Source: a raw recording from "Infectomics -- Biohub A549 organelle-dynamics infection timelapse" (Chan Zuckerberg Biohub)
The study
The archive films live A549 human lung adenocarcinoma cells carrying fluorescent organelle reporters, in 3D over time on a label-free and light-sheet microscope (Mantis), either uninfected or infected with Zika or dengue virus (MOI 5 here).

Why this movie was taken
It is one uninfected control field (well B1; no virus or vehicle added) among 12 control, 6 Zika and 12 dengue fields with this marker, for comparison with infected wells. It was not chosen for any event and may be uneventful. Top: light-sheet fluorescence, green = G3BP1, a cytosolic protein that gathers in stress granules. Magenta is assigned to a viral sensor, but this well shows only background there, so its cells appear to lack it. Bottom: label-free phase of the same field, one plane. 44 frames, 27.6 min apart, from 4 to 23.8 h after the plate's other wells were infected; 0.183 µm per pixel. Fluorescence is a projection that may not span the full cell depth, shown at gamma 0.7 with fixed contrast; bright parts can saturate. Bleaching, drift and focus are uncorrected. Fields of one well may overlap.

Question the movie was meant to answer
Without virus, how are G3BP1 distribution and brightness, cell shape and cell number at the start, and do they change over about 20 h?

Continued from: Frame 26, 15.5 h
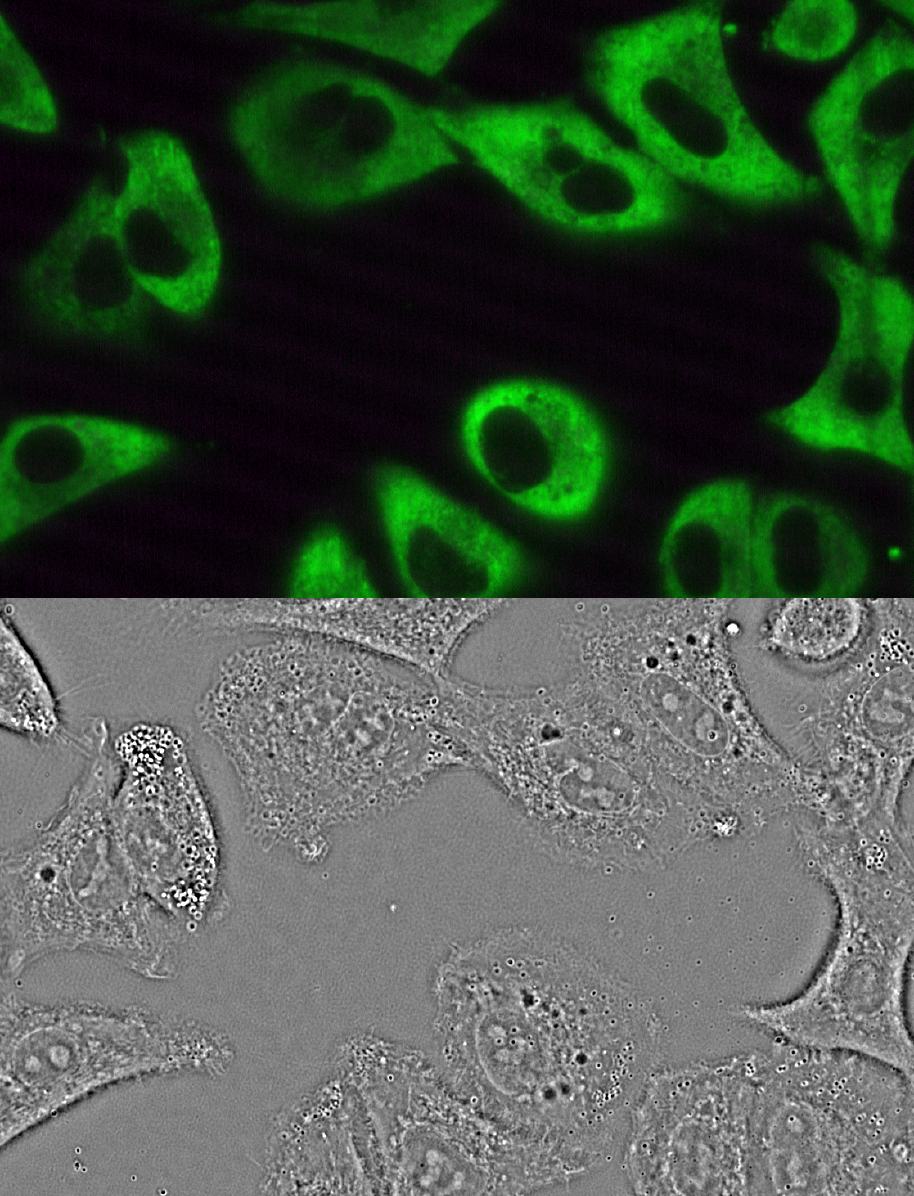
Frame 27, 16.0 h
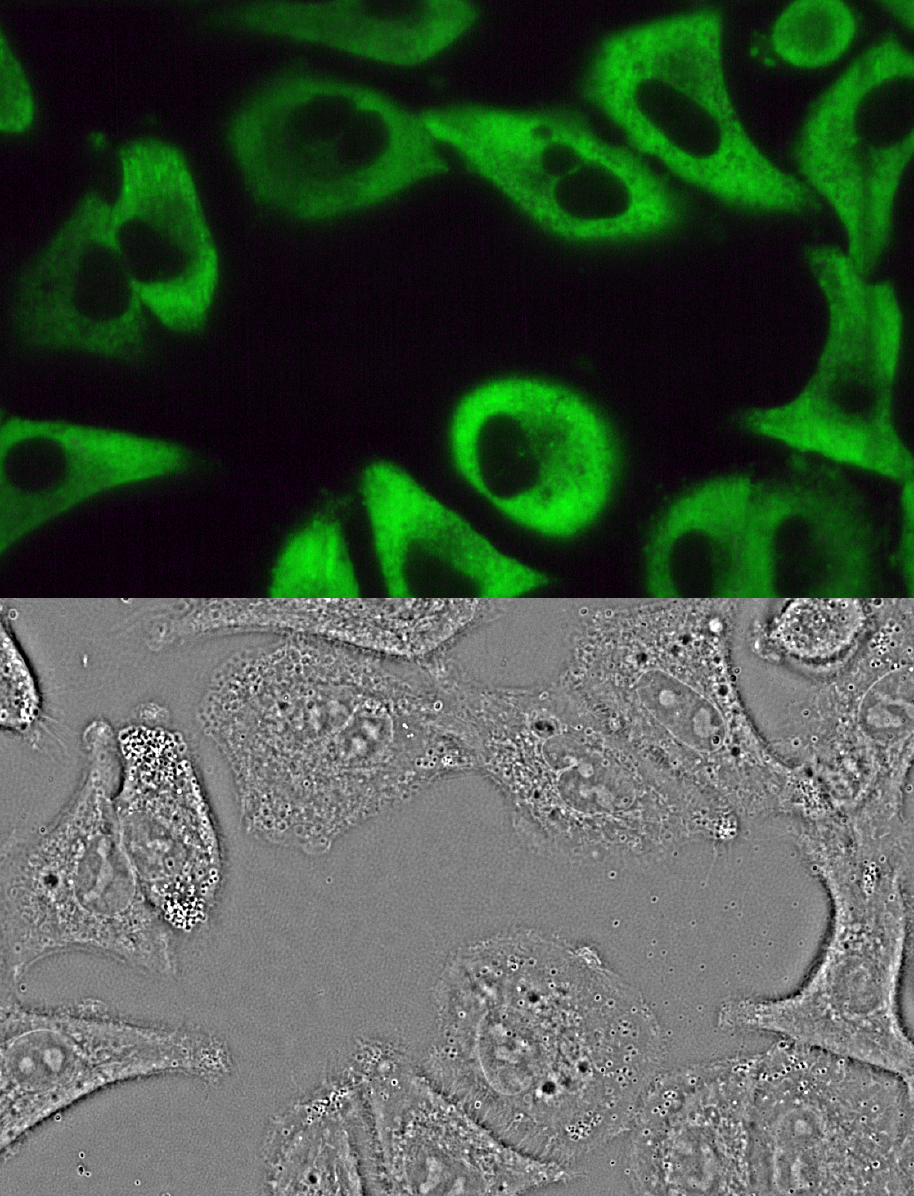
The cells in the lower group are loosening their contact by retracting one margin. The cell below the large, vacuolated cell overlapped its skirt at 15.5 h; by 16.0 h its edge is straight and smooth, and fine parallel fibres cross the strip it seems to have vacated. These are probably retraction fibres, left on old adhesions as actomyosin tension pulls the margin in. At the right edge, the tapered cell instead pushes its process a few micrometres into open substrate, and the tip changes from a point to a blunt end. The upper-left corner cell retreats further.

The large lower cell regains some G3BP1 area and its vacuoles blur in fluorescence, yet phase still shows them, so sampled depth again explains much of this. Only a tiny ruffle forms at its upper edge. Small G3BP1-containing bodies beside the round upper cell may be blebs or ruffles.

The recently divided cell still shows no boundary between its nuclei, consistent with binucleation. G3BP1 forms no stress granules, and no new division is visible.

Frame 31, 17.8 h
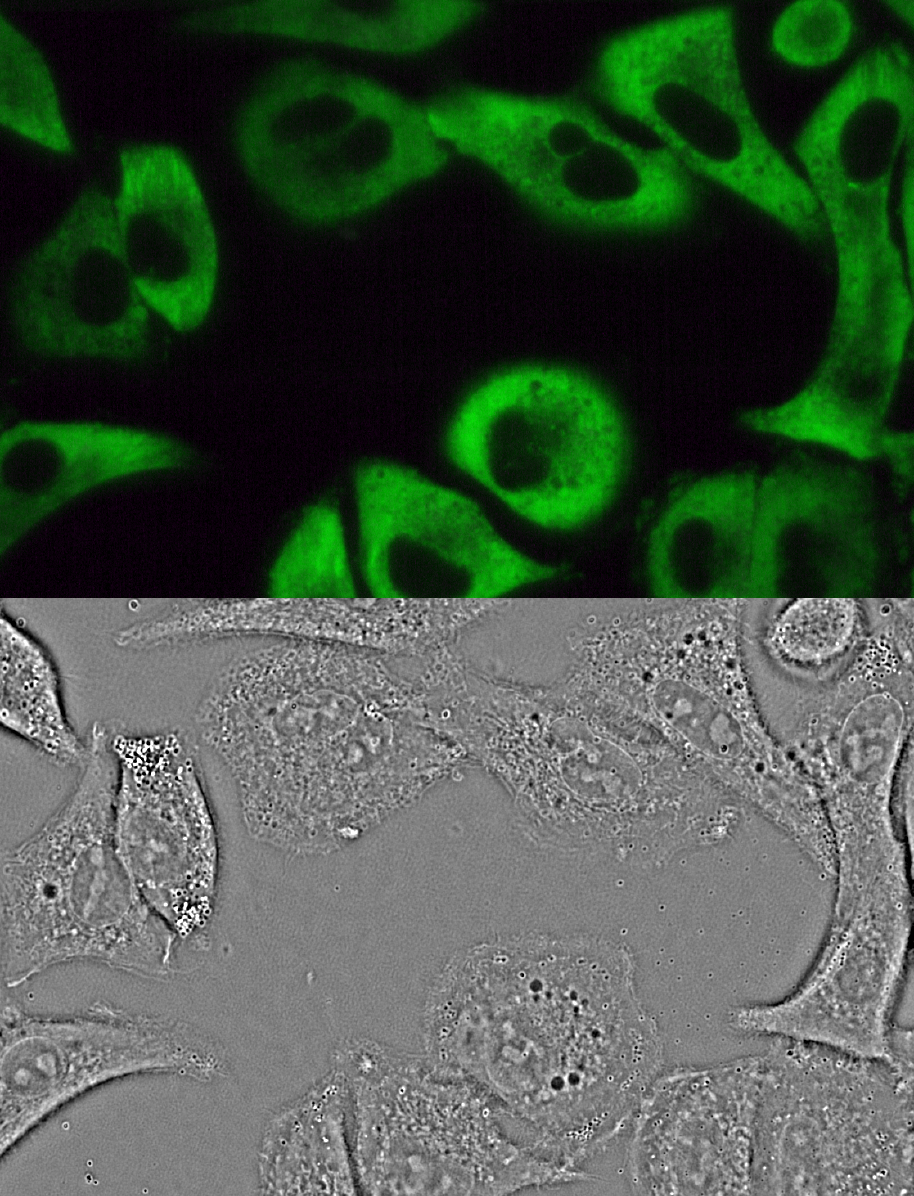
The cells are rebuilding contacts that looked loose at 16.0 h. At the right, the tapered cell and its upper neighbour close the notch between them by 17.4 h. The right cell of the bright pair stretches a tail to the same junction, and together they make a smooth concave edge, as expected of cells pulling against shared adhesions. Their G3BP1 signals look continuous, but overlap is likelier than fusion.

The cell below the large, vacuolated cell scallops its margin at 16.9 h, then pushes forward into a convex edge, so its retraction was temporary. The upper-left corner cell also reverses, re-entering with a forked front and reaching the droplet-rich pair as a wedge.

The large lower cell raises its biggest recent ruffle at 16.9 h and loses it by 17.4 h. The vacuoles seen at 17.8 h, about 2 µm wide, resemble those already present before, and no large new one follows, so this ruffle gives no sign of having captured fluid. The recently divided cell keeps two nuclei in one outline, still favouring binucleation. G3BP1 shows only isolated specks, and no division is visible.

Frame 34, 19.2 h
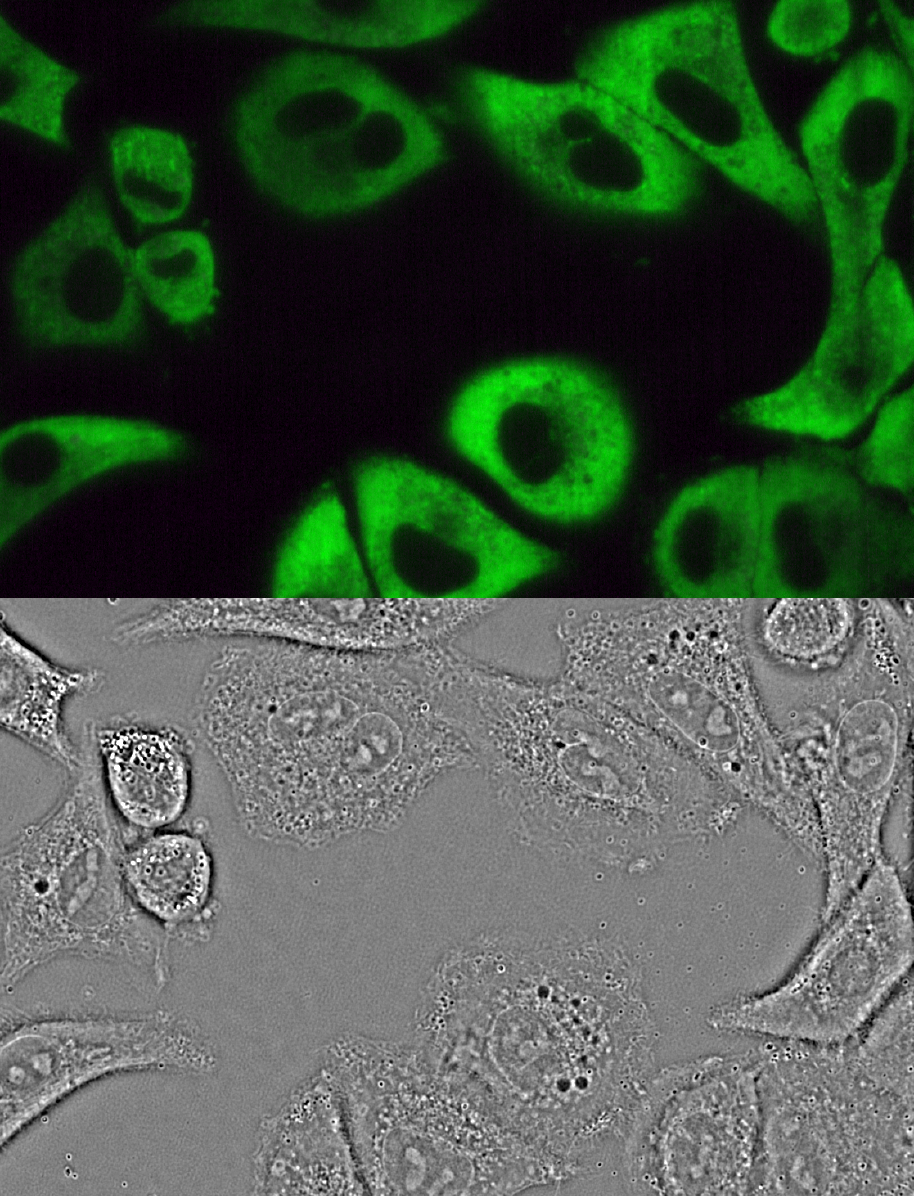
A second cell completes division: the droplet-rich member of the left pair. It still has a G3BP1-free nucleus at 18.3 h as it shortens, then becomes a sphere with G3BP1 throughout at 18.7 h, showing that the nuclear barrier has broken down. By 19.2 h it is two compact daughters, each with a bar-like G3BP1 void lying across the division axis. These are probably condensed chromosome sets or newly re-enclosing nuclei in telophase. The lower daughter blebs, consistent with high cortical tension. Droplets appear to favour the upper daughter, but one phase plane cannot establish unequal inheritance. Final abscission is unresolved.

A boundary now separates the tapered cell at the right from its upper neighbour, strengthening overlap over fusion. The bright pair's cleft narrows to a thin line, while the earlier divided cell keeps two nuclei in one outline. G3BP1 forms no stress granules, even in the mitotic cell.

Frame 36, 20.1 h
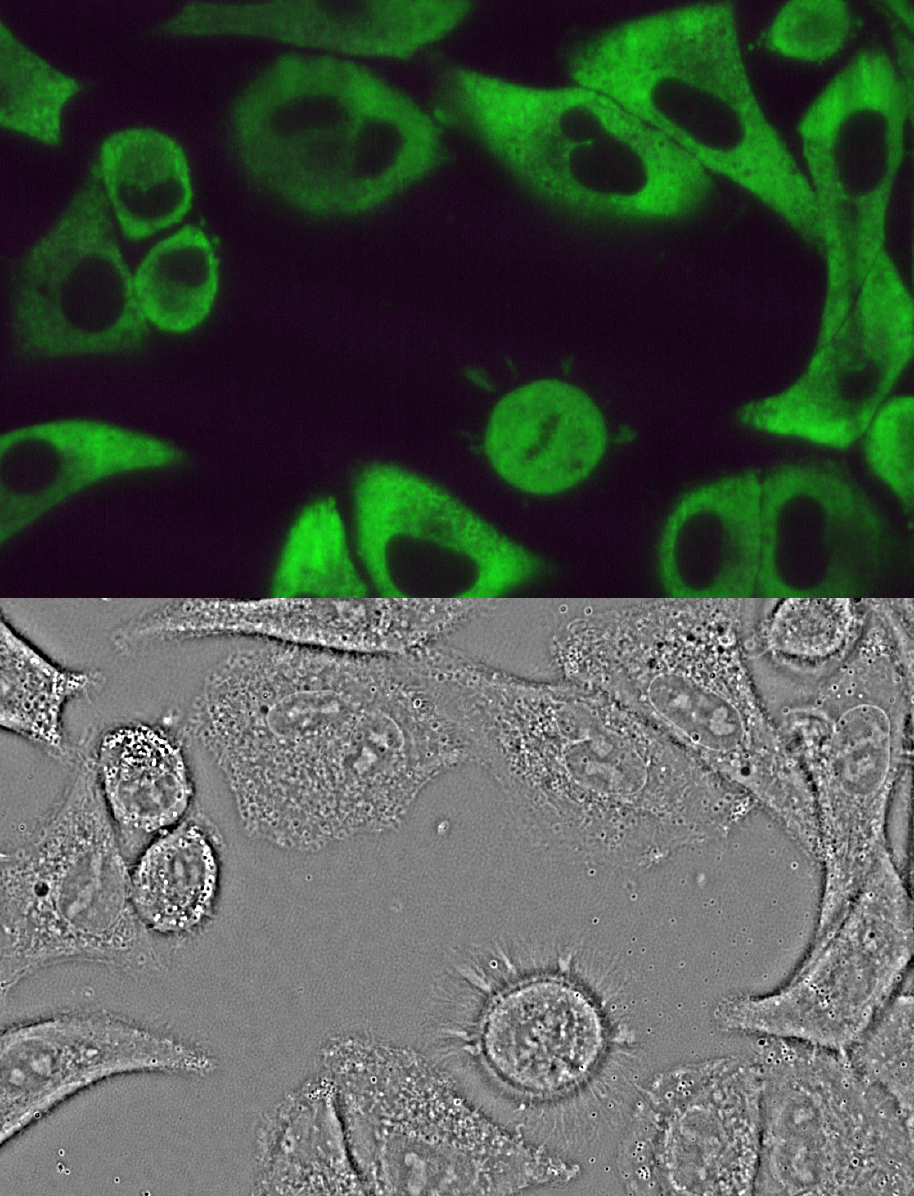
The large, vacuolated lower cell enters mitosis, the third cell seen to do so. At 19.2 h it is spread with a G3BP1-free nucleus; by 19.7 h its margin has pulled in, leaving retraction fibres, and G3BP1 fills most of the nuclear area, so the envelope has probably broken down. By 20.1 h it is a sphere with a narrow G3BP1 void across its middle, probably chromosomes aligned at metaphase and seen edge-on. Small G3BP1-containing remnants remain out on the fibres, which mark old adhesions and could guide respreading. Its ruffles are gone and few vacuoles remain visible, so macropinocytosis has probably paused, although rounding may hide vacuoles.

In the left pair's daughters, the bar-like voids broaden into rounder nuclei, as expected of mitotic exit. Blebs stud both cells at 19.7 h and thin out by 20.1 h, probably as cortical tension eases; neither cell has flattened. Droplets now show in both, weakening the suggestion of unequal inheritance. G3BP1 stays diffuse in all three, without stress granules.

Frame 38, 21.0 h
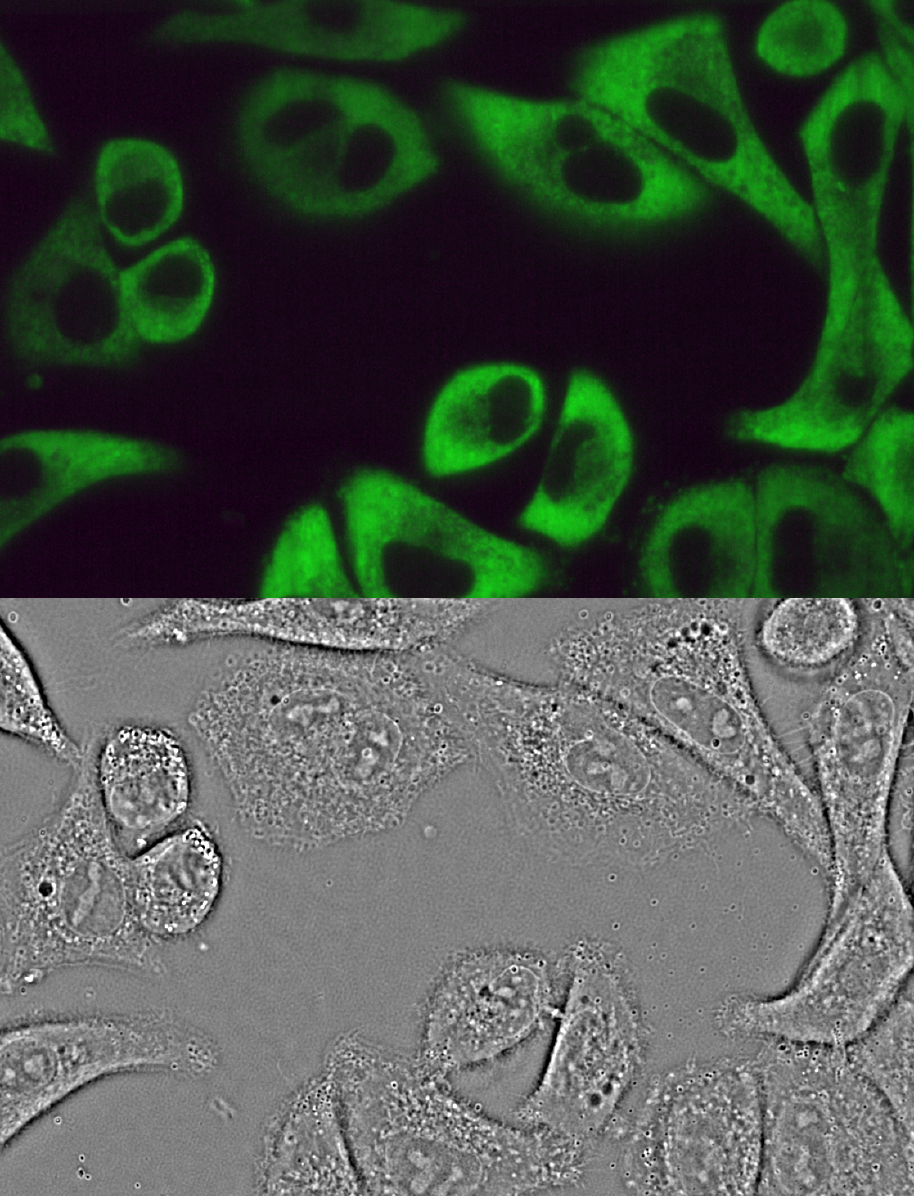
The large lower cell completes division, quickly and symmetrically. Within 28 minutes of the likely metaphase it becomes two separate bodies of similar size, placed on either side of the former G3BP1 void, which supports reading that void as the chromosome plate. At 20.6 h their nuclei are lobed G3BP1-free spaces, as expected when envelopes re-form around decondensing chromosomes. By 21.0 h one is a smooth oval, while the other is still irregular and partly hazed by G3BP1. A narrow connection with a phase-bright spot between the daughters is probably the midbody, so final abscission remains unresolved.

Both daughters are already flattening and touch the cells below, presumably re-forming adhesions, perhaps along the retraction fibres. The left pair's daughters, born over an hour earlier, have larger nuclei but stay rounded, so respreading and nuclear recovery are not tightly coupled. The upper-left corner cell withdraws again. G3BP1 remains diffuse through mitotic exit, without stress granules.

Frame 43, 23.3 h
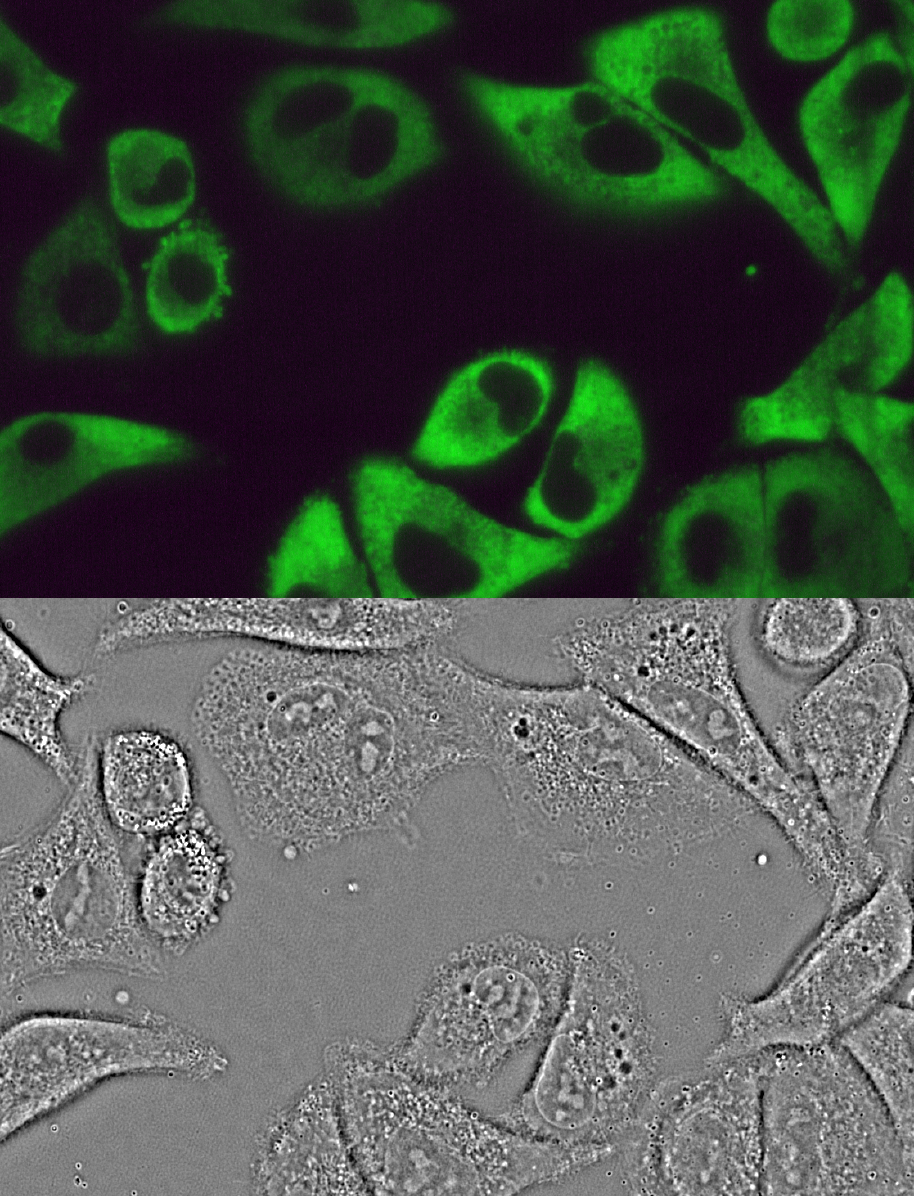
The lower group's daughters are completing mitotic exit. Their G3BP1-free nuclei clear and enlarge, with the right daughter's nucleus settling toward its lower end by 22.0 h; both become kidney-shaped, perhaps indented by the centrosome and Golgi. The phase-bright spot between them is strong to 22.4 h, faint at 22.9 h and cannot be identified at its old place by 23.3 h, suggesting abscission two hours or more after division, although focus could hide it.

The left pair's daughters remain rounded four hours after dividing. The lower one sprouts many small G3BP1-containing knobs from 22.4 h and appears to shrink slightly. Renewed cortical blebbing or early apoptosis could explain this. The round cell at the upper edge carried similar knobs around 12.7 h and survived, so knobs alone do not foretell death, and this daughter's fate is open.

At the right, the tapered cell and its upper neighbour separate as the neighbour draws its tail to a point, favouring overlap over fusion. The thin tail of the bright pair's right cell still reaches the junction in phase, so contact is remodelled rather than lost. The upper-left corner cell re-advances with a forked front. G3BP1 forms no stress granules.

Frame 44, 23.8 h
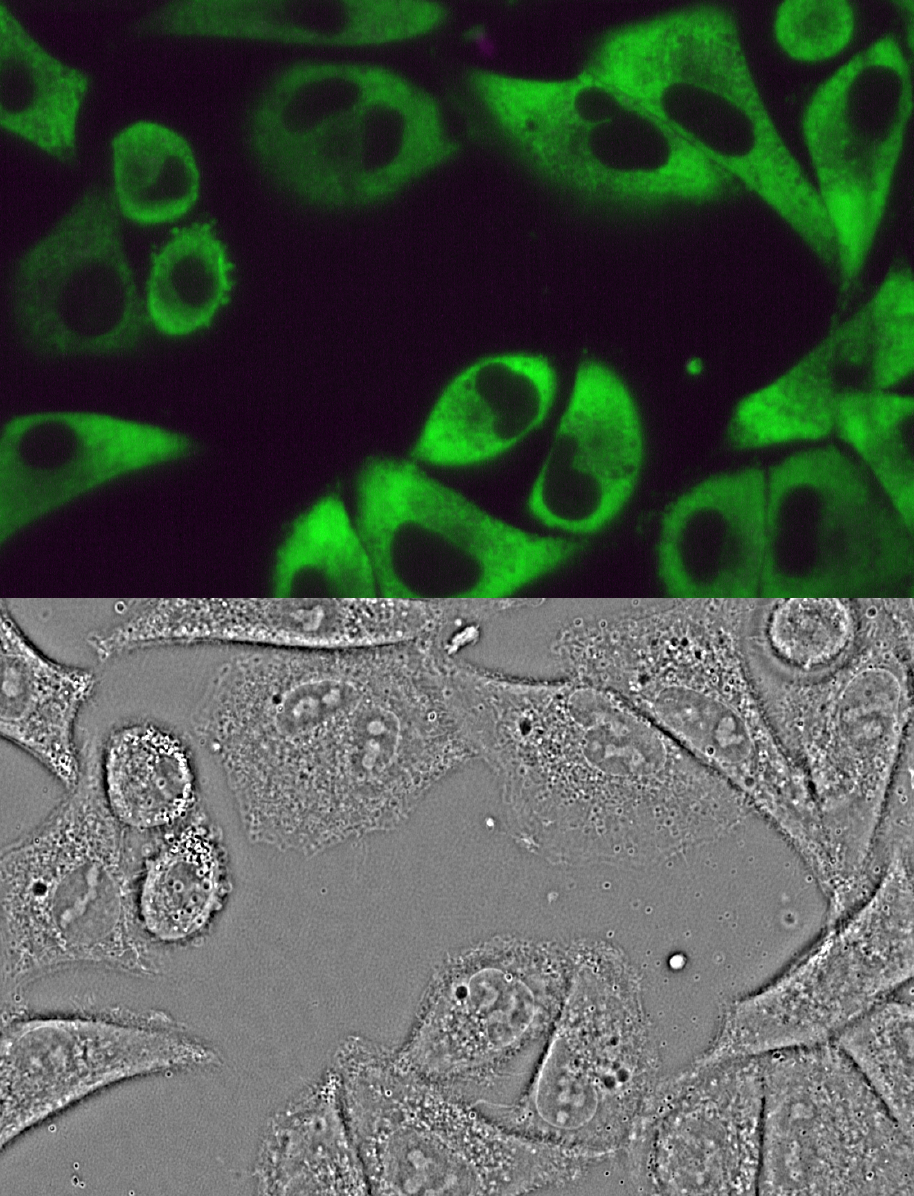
The cells end the movie still remodelling contacts and without stress granules. At the right edge, the tapered cell converts its blunt, ruffled tip into a smooth wedge above the neighbouring pair, probably as protrusion gives way to tension between adhesions. The tail of the bright pair's right cell now lies against its right neighbour, narrowing the gap between them, and the upper-left corner cell broadens its front.

The left pair's daughters remain rounded. The lower keeps its knobs and a clear nucleus without breaking up, so delayed spreading remains as plausible as early death. The lower group's daughters keep their kidney-shaped nuclei, and the first divided cell still holds two nuclei in one outline, favouring binucleation. A small G3BP1-containing body drifts through open medium, probably a shed cell fragment.

Over 20 h, G3BP1 stays cytoplasmic and diffuse in interphase while three cells enter mitosis and two yield lasting pairs of daughters. Mean brightness ends about a fifth below its start, but it follows nearly the same course in other wells, so bleaching or illumination explains it better than loss of G3BP1.

